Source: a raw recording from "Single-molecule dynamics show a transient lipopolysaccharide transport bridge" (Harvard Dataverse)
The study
The authors label one Lpt subunit at a time (LptA, B, C, D or E) in bacteria, inferred to be live Escherichia coli, and follow single molecules by TIRF, which lights only the cell side next to the coverslip. By general knowledge, these proteins carry LPS from the inner to the outer membrane.

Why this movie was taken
It is one of many recordings for measuring spot lifetimes; others in the collection are for tracking or test altered conditions. Here the cells are untreated and no stimulus is recorded. Grey is labelled LptC, the inner-membrane-anchored subunit (tag and dye unknown); cell outlines are not shown. The movie has 150 frames, 0.50 s apart (0 to 74.8 s), the start of a 200 s recording. It is a spot-rich 30.7 µm crop, enlarged to 0.080 µm per pixel, lightly smoothed, background-subtracted, at fixed contrast (the brightest objects saturate), without bleach or drift correction. Spots are diffraction-limited; they can vanish by bleaching, blinking or leaving the lit zone, and some may be dye on the glass.

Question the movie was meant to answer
How long do individual LptC spots remain visible, and do they stay in place or move?

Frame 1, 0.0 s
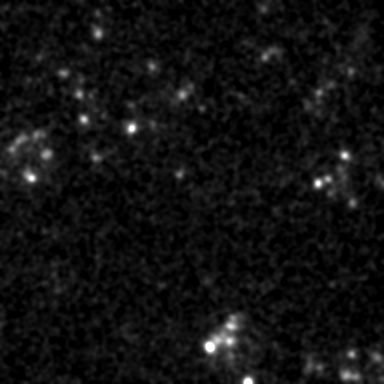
LptC sits in the inner membrane of what are inferred to be live E. coli, anchored by one helix with its main domain in the periplasm. In other work, the ABC transporter LptB2FG extracts LPS from the inner membrane and uses ATP to push it onto LptC. LptC passes it to LptA, which bridges the periplasm to LptD/E in the outer membrane, where LPS is inserted at the cell surface. An LptC locked into such a bridge should barely move, because LptD/E is nearly immobile, whereas free LptC, or LptC in an unbridged transporter, should diffuse in the inner membrane. Spot lifetime and motion therefore probe how stably LptC is held.

At the start, labelled LptC appears as sparse, compact spots, some isolated and others in groups a few micrometres across, about the size of one or two cells, with empty glass probably between. The sharp spots suggest molecules that stay nearly still during one exposure; the fainter haze within some groups could be faster-moving or deeper LptC. The brightest spots may hold several LptC molecules, or be dye on the glass. One frame cannot yet show whether any spot is bound, and bleaching will limit the lifetimes that follow.

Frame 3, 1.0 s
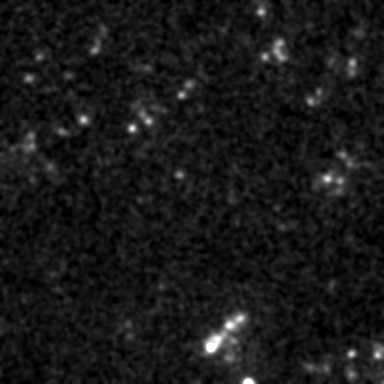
LptC already behaves as two populations: some molecules hold their place for the full second, while others move, appear or vanish between exposures. Several isolated spots stay within about one spot width in all three frames, as expected if LptC is held by a bridge to LptD/E, although dye on the glass would look the same.

Within the groups, the pattern is reshuffled every half second, which fits unbridged LptC diffusing in the inner membrane. One elongated spot seems to shift about 1 µm, but a swap between neighbouring molecules could mimic this. In the densest group, LptC rearranges into a line about 3–4 µm long, probably along one rod-shaped cell, while its brightest end stays put.

Two bright, stationary spots in different groups last through 0.5 s and are gone by 1.0 s. Release followed by diffusion, bleaching or blinking could each explain that. New spots elsewhere cannot come from bleaching; LptC slowing down, entering the lit zone or its dye recovering from a dark state could produce them.

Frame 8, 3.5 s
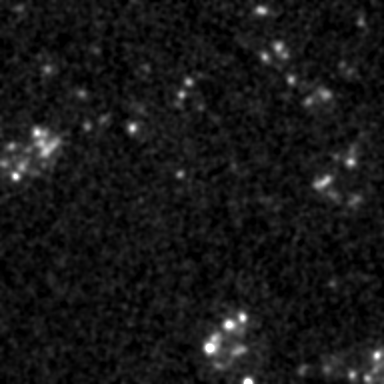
LptC keeps its two behaviours, and the held fraction now looks more stable. Several molecules, isolated or in small groups, have kept their place since 1.0 s, though some dim briefly, so disappearance for one frame need not mean release. Beside one of them, a neighbouring LptC comes closer by 1.5 s and is gone at 2.0 s, as the stationary spot brightens. The two may have overlapped briefly, but flicker could mimic this.

LptC also appears to become held: near the upper right group, a spot appears at 2.0 s and stays to 3.5 s. This fits capture by a bridge, although dye recovery could look the same.

At the left, a scattered group dims at 2.0 s, then gains spots, one fixed from 2.0 s onward. Its rise could reflect LptC arriving or slowing, or membrane moving nearer the glass.

The line in the densest group breaks up after 2.5 s, but its brightest end persists. Flanking LptC lies nearly 2 µm away, so this group probably spans neighbouring cells.

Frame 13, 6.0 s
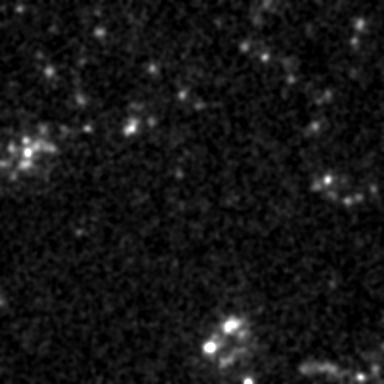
Held LptC stays in place while mobile LptC explores areas about the size of a cell. The isolated molecule beside the scattered left group keeps its position throughout, even as other LptC comes close from 5.0 s. Another spot between it and that group fades at 4.0–4.5 s and is back at the same place by 5.5 s; at 5.0 s an LptC lies about 1.4 µm to one side. Dye blinking beside a passing molecule explains this most simply, though a brief release and recapture at the same bridge could too, so gaps may split one binding event into several apparent lifetimes.

Above the left group, LptC seems to wander about 1 µm and come back, as expected for diffusion within one cell's inner membrane, although molecules could be swapping. Within that group, one spot holds its place from 5.0 s and brightens, perhaps as a second LptC joins.

In the densest group, the line re-forms at 4.0 s along the same axis, supporting one cell body. Its brightest end elongates until 5.5 s, then becomes compact again, probably because a neighbouring LptC left or went dark.

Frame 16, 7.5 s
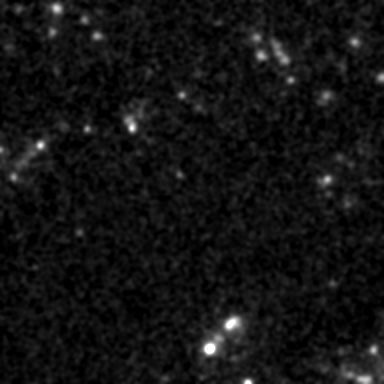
Most labelled LptC in the left group disappears over this interval, leaving two held spots in what is probably one cell. The group's brightest spot, probably the one seen holding from 5.0 s, is still in place at 6.5 s but gone by 7.0 s, so it lasted only about 2 s. Bleaching or release could explain that.

One LptC at the group's lower edge stays put throughout, and another near its upper edge holds from 6.5 s. By 7.5 s a faint streak joins them over about 3 µm. It is probably unbridged LptC blurred as it diffuses along the inner membrane. The isolated neighbour stays fixed and visible, so a field-wide focus change is unlikely, though local membrane movement or several dyes going dark could thin the group.

Above this group, a spot vanishes at 6.5 s, returns to its place at 7.0 s and is gone at 7.5 s. Blinking or exchange now seems as likely as the single wandering molecule I suggested earlier.

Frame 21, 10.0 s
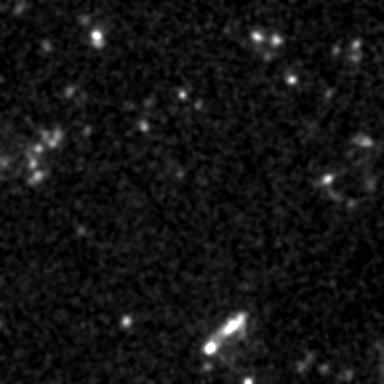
The left group fills with LptC again, so its earlier thinning was not permanent bleaching of the whole pool. Mobile LptC spreads around the upper held spot by 8.5 s, then shows as several changing spots from 9.0 s, probably as molecules diffuse back into the lit membrane, slow down or leave dark states. The upper spot stays within about a spot width to 10.0 s, around 3.5 s in total, whereas the lower one fades by 9.0 s. By 10.0 s a spot lies about 2 µm to one side of that lower site, so the group may include more than one cell.

To its right, LptC stays put through 8.5 s, dims, and is gone at 9.5 s; another spot appears about 1 µm away at 10.0 s. Release and diffusion could explain this, but so could bleaching and a second molecule.

In both right-hand groups, one LptC stays fixed as neighbours reshuffle, which argues for local tethering rather than a generally immobile membrane. A new isolated spot, beginning at 9.5 s, could be LptC or dye settling on glass.

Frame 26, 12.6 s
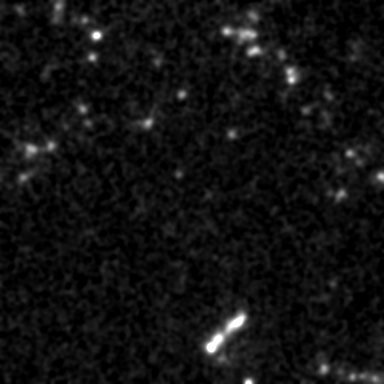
LptC shows clearer cases of holding in place and of one molecule moving away from another. Near the top left, LptC probably drifts from a stationary neighbour: the separation grows from about 0.6 µm at 10.0 s to 1.7 µm at 12.6 s, while the neighbour stays put. This suggests slow diffusion in the inner membrane, though exchange of molecules could mimic it.

In the upper right, LptC appears at 10.5 s and keeps its place through 12.6 s as nearby molecules reshuffle, consistent with bridge capture or dye recovery. A long-held LptC below it gains a neighbour about 0.7 µm away by 12.0 s.

Lower on the right, the previously fixed LptC weakens after 10.0 s and is no longer distinct at its site by 12.6 s; bleaching or release would both fit. The left group settles into roughly three persistent sites, while LptC in the densest group redistributes along the probable cell axis.

The isolated spot from 9.5 s is gone by 10.5 s, so stable attachment to glass is unlikely.

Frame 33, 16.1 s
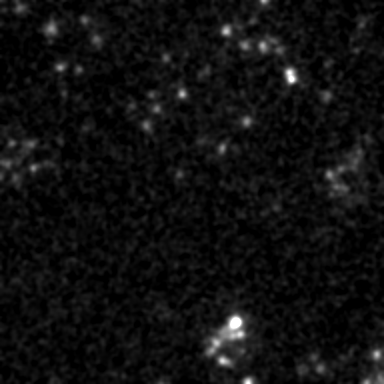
LptC gives its best example yet of moving and then stopping. Between the upper right and the centre, one isolated LptC shifts about 1.3 µm from 12.6 to 14.1 s, then holds its place through 16.1 s. This fits membrane diffusion ending in capture by a bridge, although it is faint at 14.1 s and molecules could have swapped. About 3 µm away, another LptC is fixed from 15.1 s.

Other holds end. The bright stationary LptC at the top left is steady to 14.6 s, weak at 15.1 s and gone from its site at 15.6 s, consistent with blinking, bleaching or release. The one at the right edge fades more gradually. The close pair in the upper right persists, so loss is not field-wide.

In the densest group, the line loses its bright lower end between 15.6 and 16.1 s, while its upper end stays and LptC accumulates beside it, probably in an adjacent cell or across a wider lit membrane.

The left group's three sites hold until about 14.1 s; by 15.1 s they are replaced by dimmer, changing spots.

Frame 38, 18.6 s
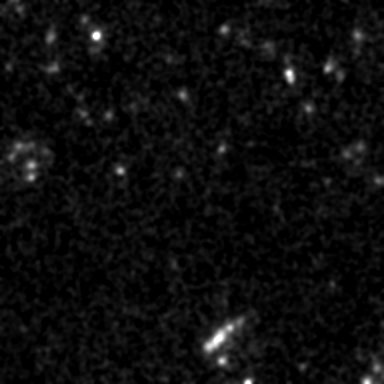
LptC in the densest group gives up its longest-lived bright site. The upper end stretches along the probable cell axis from 16.6 s, and by 18.1 s the brightest LptC lies about 2 µm down the line. Several molecules may have been released there and diffused along the inner membrane, though bleaching at one site and brightening at another could look the same. A flanking LptC stays fixed throughout, so a local focus change is less likely.

The LptC that moved and then stopped at about 14.1 s is still at its new site at 18.6 s, a hold of at least 4.5 s, as expected if it was captured. The one fixed from 15.1 s dims at 17.6 s and is gone by 18.6 s, about 3 s in all. A central LptC has not left its place since the start, while neighbours come and go within 1 µm of it.

New holds begin too: at the top left, LptC is back at 16.6 s at exactly the site that emptied at 15.6 s and is as bright as before, and it keeps its place for 2 s. Blinking explains this most simply, although the same bridge could have captured LptC again. To the right of the left group, LptC appears at 18.1 s and is still there at 18.6 s, too briefly to call bound.

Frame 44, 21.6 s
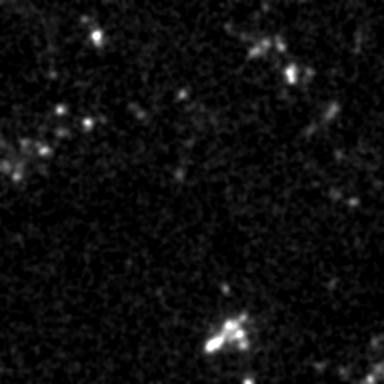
LptC is captured again in the region between the left group and the top left. One molecule is in place from 20.1 s and another from 20.6 s; both then become brighter and more compact while staying within about a spot width. Nearby, a streak about 2 µm long at 21.1 s gives way to a compact spot by 21.6 s, as if diffusing LptC slowed. Bridge capture would explain these changes, but dye recovery or closer membrane could too.

Holds span a wide range. The LptC that appeared at 18.1 s right of the left group stays fixed to 20.6 s, dims and is gone by 21.6 s, lasting about 3 s; release and bleaching look alike. The top-left LptC has now held for 5 s, and the central one persists as neighbours change.

In the densest group, the flanking LptC is lost by 20.1 s. A side arm of LptC then extends from the line's upper part, probably in an adjacent cell or more of the same cell's lit membrane.

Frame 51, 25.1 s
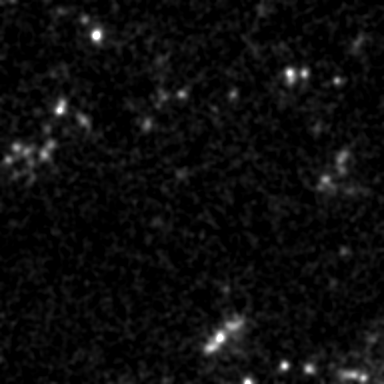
LptC's two recent captures near the left group now part ways. One molecule stays within a spot width throughout, a hold of about 5 s. The other stretches from 22.1 s and dims; by 24.1 s a weak signal lies about 0.8 µm away. That fits release from a bridge followed by slow diffusion, or bleaching with a second LptC nearby, so this capture was brief.

The top-left LptC has now held its place for about 8.5 s, and the central one also persists. In the upper right, the close pair remains as the haze beside it disappears by 25.1 s, leaving held LptC while mobile LptC moves off or goes dark.

In the densest group, the side arm fades between 24.1 and 25.1 s while the line stays, which supports an adjacent cell more than one shared membrane. Toward the bottom right, two LptC spots appear by 24.1 s and nearly keep their places for 1 s, consistent with new capture or dye recovery.

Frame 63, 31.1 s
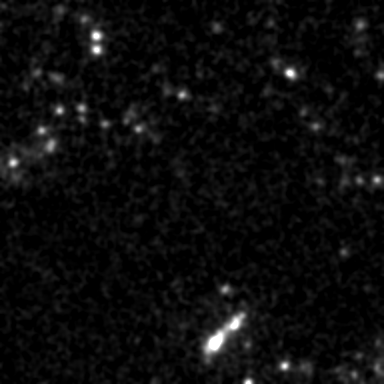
LptC shows its longest hold at the centre, where one molecule has kept its place since the start, 31 s so far, as expected of LptC held by a bridge, though dye on glass would also stay still. The top-left molecule, back at its site since 16.6 s, is still there after about 14.5 s. About 1.2 µm from it, another LptC appears by 29.1 s and is bright and compact by 31.1 s, consistent with capture or dye recovery.

Near the left group, the molecule captured just after 20 s has now held for over 10 s. Its former companion fades away by 29.1 s, then LptC reappears within about 1 µm by 30.1 s; recapture, blinking or a different molecule would all fit.

Other holds end. In the upper right, the LptC about 1.2 µm from the close pair shifts slightly and is gone by 27.6 s. The close pair itself loses one partner at 30.6 s, after it had kept its place since 2.0 s, about 28 s. One of the two bottom-right molecules dims at 26.1 s; the other has lasted about 7 s, missing only at 28.6 s, which suggests a blink. Bleaching or release could explain the losses.

In the densest group, the bright LptC shifts toward the line's upper end by 28.1 s and is strongest at the lower end again by 31.1 s, as expected if mobile LptC redistributes along one cell membrane.

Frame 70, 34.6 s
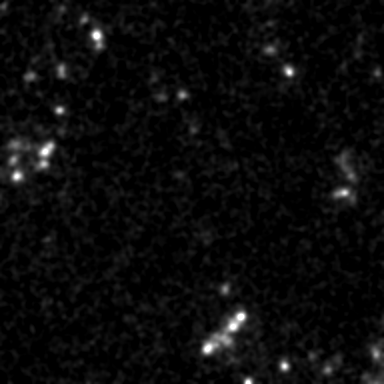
LptC in the densest group gives up its concentrated lower site. The signal there weakens from 31.1 s and is diffuse by 34.1 s, with the upper end now brightest; by 34.6 s LptC is resolved as several spots along the same probable cell axis. Release and spreading in the inner membrane would fit, although several dyes bleaching could unmask dimmer neighbours. A flanking LptC stays put; it lies on the opposite side of the line from the one lost at 20.1 s and has been there since about that time.

The left group changes differently: one LptC at its upper margin stays fixed through 34.1 s, while those below it reshuffle and then brighten together at 34.6 s. Several molecules slowing at once is possible, but membrane moving closer to the glass is at least as likely.

In the top-left pair, one LptC holds while its partner, after shifting about 0.4 µm, dims sharply by 33.1 s. Below the left group, an isolated LptC appears at 31.6 s, stays fixed to 34.1 s and is nearly gone at 34.6 s, a hold of about 3 s; dye briefly on glass could mimic it. The remaining bottom-right LptC has now lasted over 10 s.

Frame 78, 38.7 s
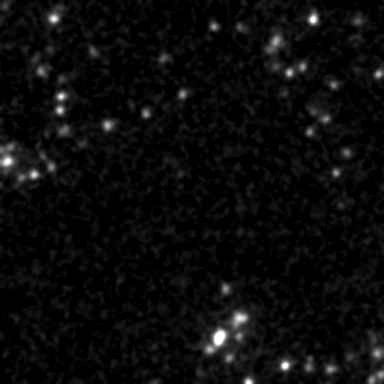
LptC begins new holds as a long one ends. The LptC at the top-left site, back there since 16.6 s, dims at 36.1 s and is gone at 36.6 s, about 19 s in all; bleaching is increasingly likely to limit holds this long. The central LptC, fixed since the start, outlasts it. Nearer the left group, the molecule captured just after 20 s stays put and gains a neighbour about 1.1 µm away by 36.1 s. Both then hold their places for 2.5 s, consistent with two separate bridges.

In the densest group, the brightest LptC lies at the lower end at 37.1 s and about 1.2 µm up the probable cell axis by 38.2 s. Both sites are bright at 37.6 s, so at least two molecules are involved, and one being captured as another is released or goes dark fits better than one molecule moving. Flanking LptC remains fixed.

By 38.7 s, LptC spots are scattered across the upper half, so cells may lie in some of the gaps, although dye landing on glass would look the same. The steady central molecule argues against a general focus change.

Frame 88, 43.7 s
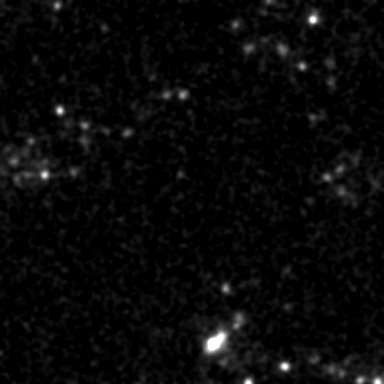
LptC in the neighbouring pair above the left group shows that holds end one molecule at a time. Both stay fixed through 42.7 s, then one is gone by 43.7 s while the other, about 1.1 µm away, remains bright. The upper right likewise loses one long-held LptC by 43.7 s, after about 30 s in place. Release of single LptC molecules or one-step bleaching fits both losses better than membrane leaving the lit zone. The central LptC is still in place after 43.7 s.

In the left group, LptC nearly vanishes by 40.2 s, returns by 42.2 s and keeps rearranging, as expected for a mobile pool, though membrane moving relative to the glass could contribute. In the densest group, LptC forms a line about 4 µm long at 41.2 s, then concentrates toward its lower end as the upper part dims; the flanking LptC stays fixed.

The bottom-right LptC has probably held for nearly 20 s. Several of the scattered spots in the gaps are gone by 39.7 s, so those were brief: mobile LptC passing through the lit membrane, or short contacts of dye with glass.

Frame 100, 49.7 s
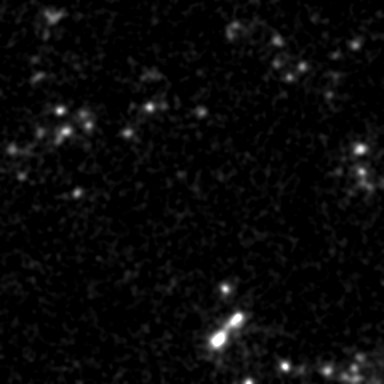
LptC at the centre gives up a hold that had lasted from the start: it is in place at 43.7 s and gone at 44.2 s, after about 44 s at nearly constant brightness. Such a one-step end fits a single molecule that bleached or was released.

In the densest group, LptC redistributes along its probable cell axis again. The upper end stays weak to 47.7 s, partly fills by 48.7 s and is compact and bright at 49.7 s, about 2.2 µm from the persistent lower site. LptC diffusing along the inner membrane and becoming held there fits, as does dye recovery. The flanking LptC stays fixed.

Above the left group, the surviving bright LptC keeps its place for the full 6 s. To its right, a molecule holds from 45.7 s. About 2.5 µm from it, LptC disappears from its site by 44.7 s, a spot lies about 1.1 µm away at 45.7 s, and the original site is occupied again from 46.7 s. Return to the same bridge or capture of another LptC could explain this, as could blinking beside a passing molecule.

At the upper right, a bright LptC fixed through 48.7 s drops to a faint remnant at the same place by 49.2 s; blinking, bleaching or release would fit. The bottom-right molecule has now held for about 25 s, so bleaching has not removed every long-held label.

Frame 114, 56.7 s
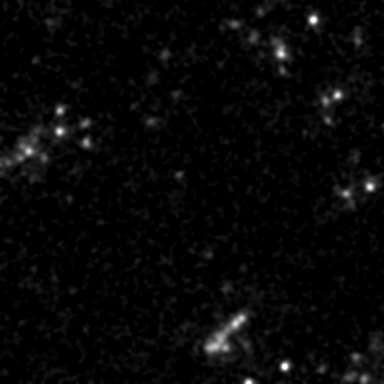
LptC at the upper right returns to exactly the place it left: the bright spot that dropped at 49.2 s is back at 51.2 s, as bright as before, and stays. A faint signal remained there meanwhile, so a dye blink is likelier than release and recapture, and one hold can be split by a gap of about 2 s. Another upper-right LptC holds from 51.2 s.

In the densest group, LptC redistributes along the probable cell axis, then its signal drops between 54.2 and 55.7 s, mainly at the lower end, leaving a dimmer line of several spots. The flanking LptC dims at 52–54 s, recovers, and is nearly gone at 56.7 s, after about 36 s. Bleaching or release would fit both losses, as would local membrane lifting; steady spots nearby argue against field-wide defocus.

At the right edge, the bright LptC is much weaker by 50.7 s, while another, about 3 µm away, keeps its place from 50.2 to 56.7 s as neighbours reshuffle, consistent with capture.

Right of the left group, the LptC held since 45.7 s is lost at 54.2 s. A weak signal about 1.4 µm away was already there before the loss, so it need not be the released molecule. About 2 µm from the former central site, an LptC held from 46.7 s is gone at 56.7 s, about 10 s in all. The bottom-right spot now exceeds 32 s, so dye stuck to glass becomes a stronger alternative to a very stable bridge.

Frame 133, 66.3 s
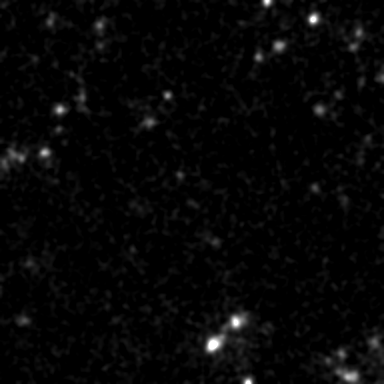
LptC in the densest group is a pool that keeps redistributing, not one that has simply bleached away. After its drop, the line brightens at both ends by 58.2 s, and its lower end fades at 59.7 s, returns at 61.2 s, turns diffuse at 64.8 s and is compact again at 66.3 s, about 2.5 µm from the upper spot. Bleaching alone cannot explain this unless fresh LptC replaces what is lost; diffusion with repeated holding, dye recovery or membrane moving near the glass remain possible.

Above the left group, one LptC stays fixed throughout. Its lower neighbour is steady to 58.2 s, elongates, then reappears about 0.4 µm away and holds, with flicker, from 61.2 to 64.8 s. Release and recapture nearby would fit, as would exchange with another LptC.

What is probably the long-held bottom-right molecule is lost between 58.2 and 59.7 s, after roughly 35 s, so its attachment or its label was not permanent; release, bleaching or detachment from glass look alike. The bright upper-right LptC holds throughout, arguing against field-wide defocus.

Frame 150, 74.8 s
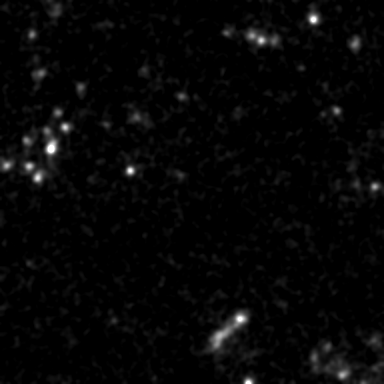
LptC above the left group ends the longest hold of the movie. It has kept its place since about 21 s, roughly 53 s, at nearly constant brightness, and drops abruptly between 73.8 and 74.3 s; a dimmer spot lies within 0.2 µm at 74.8 s. Bleaching, release or exchange with another LptC would fit.

Below it, LptC refills the left group, and several molecules become held. One brightens by 69.3 s and keeps its place through 74.8 s. A second site below it is occupied at 70.3 s, empty or faint to 71.8 s and filled again by 73.3 s. Capture by bridges fits, with either rebinding or blinking explaining the gap. An isolated spot also holds from 70.8 s, though it could be dye on glass.

In the densest group, the brightest LptC is at the upper end at 71.8 s and the lower by 73.3 s, about 2 µm away. That is compatible with diffusion along one inner membrane, but dye blinking could mimic it.

At the top, one LptC holds from 67.8 to 73.3 s and is gone by 74.8 s, while the bright upper-right one persists. Visible holds thus range from seconds to tens of seconds beside a mobile pool; bleaching prevents reading them directly as bridge lifetimes.

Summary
LptC sits in the inner membrane. In other work, it receives LPS from the ATP-driven LptB2FG transporter and passes it through LptA to LptD/E in the outer membrane (PMC8727689). Another inner-membrane protein, TolA, slows to outer-membrane-protein mobility when a link joins it to them (PMC5852019), so a bridged LptC should stay put and a free one diffuse.

LptC showed both behaviours without any stimulus. Held and moving spots were already separable by 1.0 s. One LptC apparently moved about 1.3 µm, then stopped from about 14.1 s to 20.1 s, as expected if a diffusing molecule met a bridge. A central LptC held from the start to 43.7 s, and one near the left group from about 21 s to 73.8 s. Both ended abruptly, as single molecules do. Many other holds ended in seconds.

In the densest group, LptC repeatedly redistributed along a line about 4 µm long, probably one cell; the line dimmed and recovered several times and was still there at 74.8 s. Spots per frame fell only from about 40 to 29, so new LptC or dye signal largely replaced what was lost.

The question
The movie answers this partly. Many LptC spots keep their place within about a spot width. Visible holds run from about 2–3 s (5.0–6.5 s; 31.6–34.1 s) through about 35 s (bottom right, lost by 59.7 s) to 44 s (centre) and 53 s (near the left group). Others seem to move about 1–2 µm (10.0–14.1 s) or reshuffle within groups (0–1.0 s).

One bright spot at the lower edge stays put in every frame. It shows there is little drift, but it could be dye on glass, and the longest-held LptC spots are just as still. In another LptC recording with cell bodies shown, about nine in ten bright spots lay within 0.5 µm of a cell, but the most persistent ones lay just outside the outlines, so very long holds deserve most suspicion. In a recording with dark gaps, hold survival per exposure was similar to here although frames were 2.6 times farther apart, which hints that light dose ends many holds; it is one recording from another day. Bleaching, blinking, crowding and missing cell outlines prevent reading these times as bridge lifetimes.

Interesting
1. LptC reappears at the same sites. The top-left site empties at 15.6 s and is filled again at 16.6 s; the bright upper-right spot dims at 49.2 s and is back in exactly the same place by 51.2 s. A bridge could outlast one LptC and capture another, but I favour blinking, because a faint signal stayed at the upper-right site. Confidence is moderate. Two-colour LptC and LptD, with dye blinking measured on fixed cells, would test it.

2. LptC in the densest group favours one end and then the other: the lower end at 43.7 s, the upper end at 74.8 s. The ends do not trade signal, though: their brightness varies almost independently, each over about 1 s. Separate arrivals, losses or blinks at each end fit better than one set of molecules shuttling. I am fairly sure of the redistribution, but unsure of its cause. A membrane outline and faster tracking would help.

3. The left group dims and brightens partly as a unit (7.0–10.0, 34.6, 40.2–42.2 s). Its upper and lower halves vary together weakly, and neither follows the other groups, so field-wide focus is not the cause. The cell may rock against the glass, or the halves may share mobile LptC. I cannot choose between these. A uniform inner-membrane marker imaged alongside LptC would separate them.

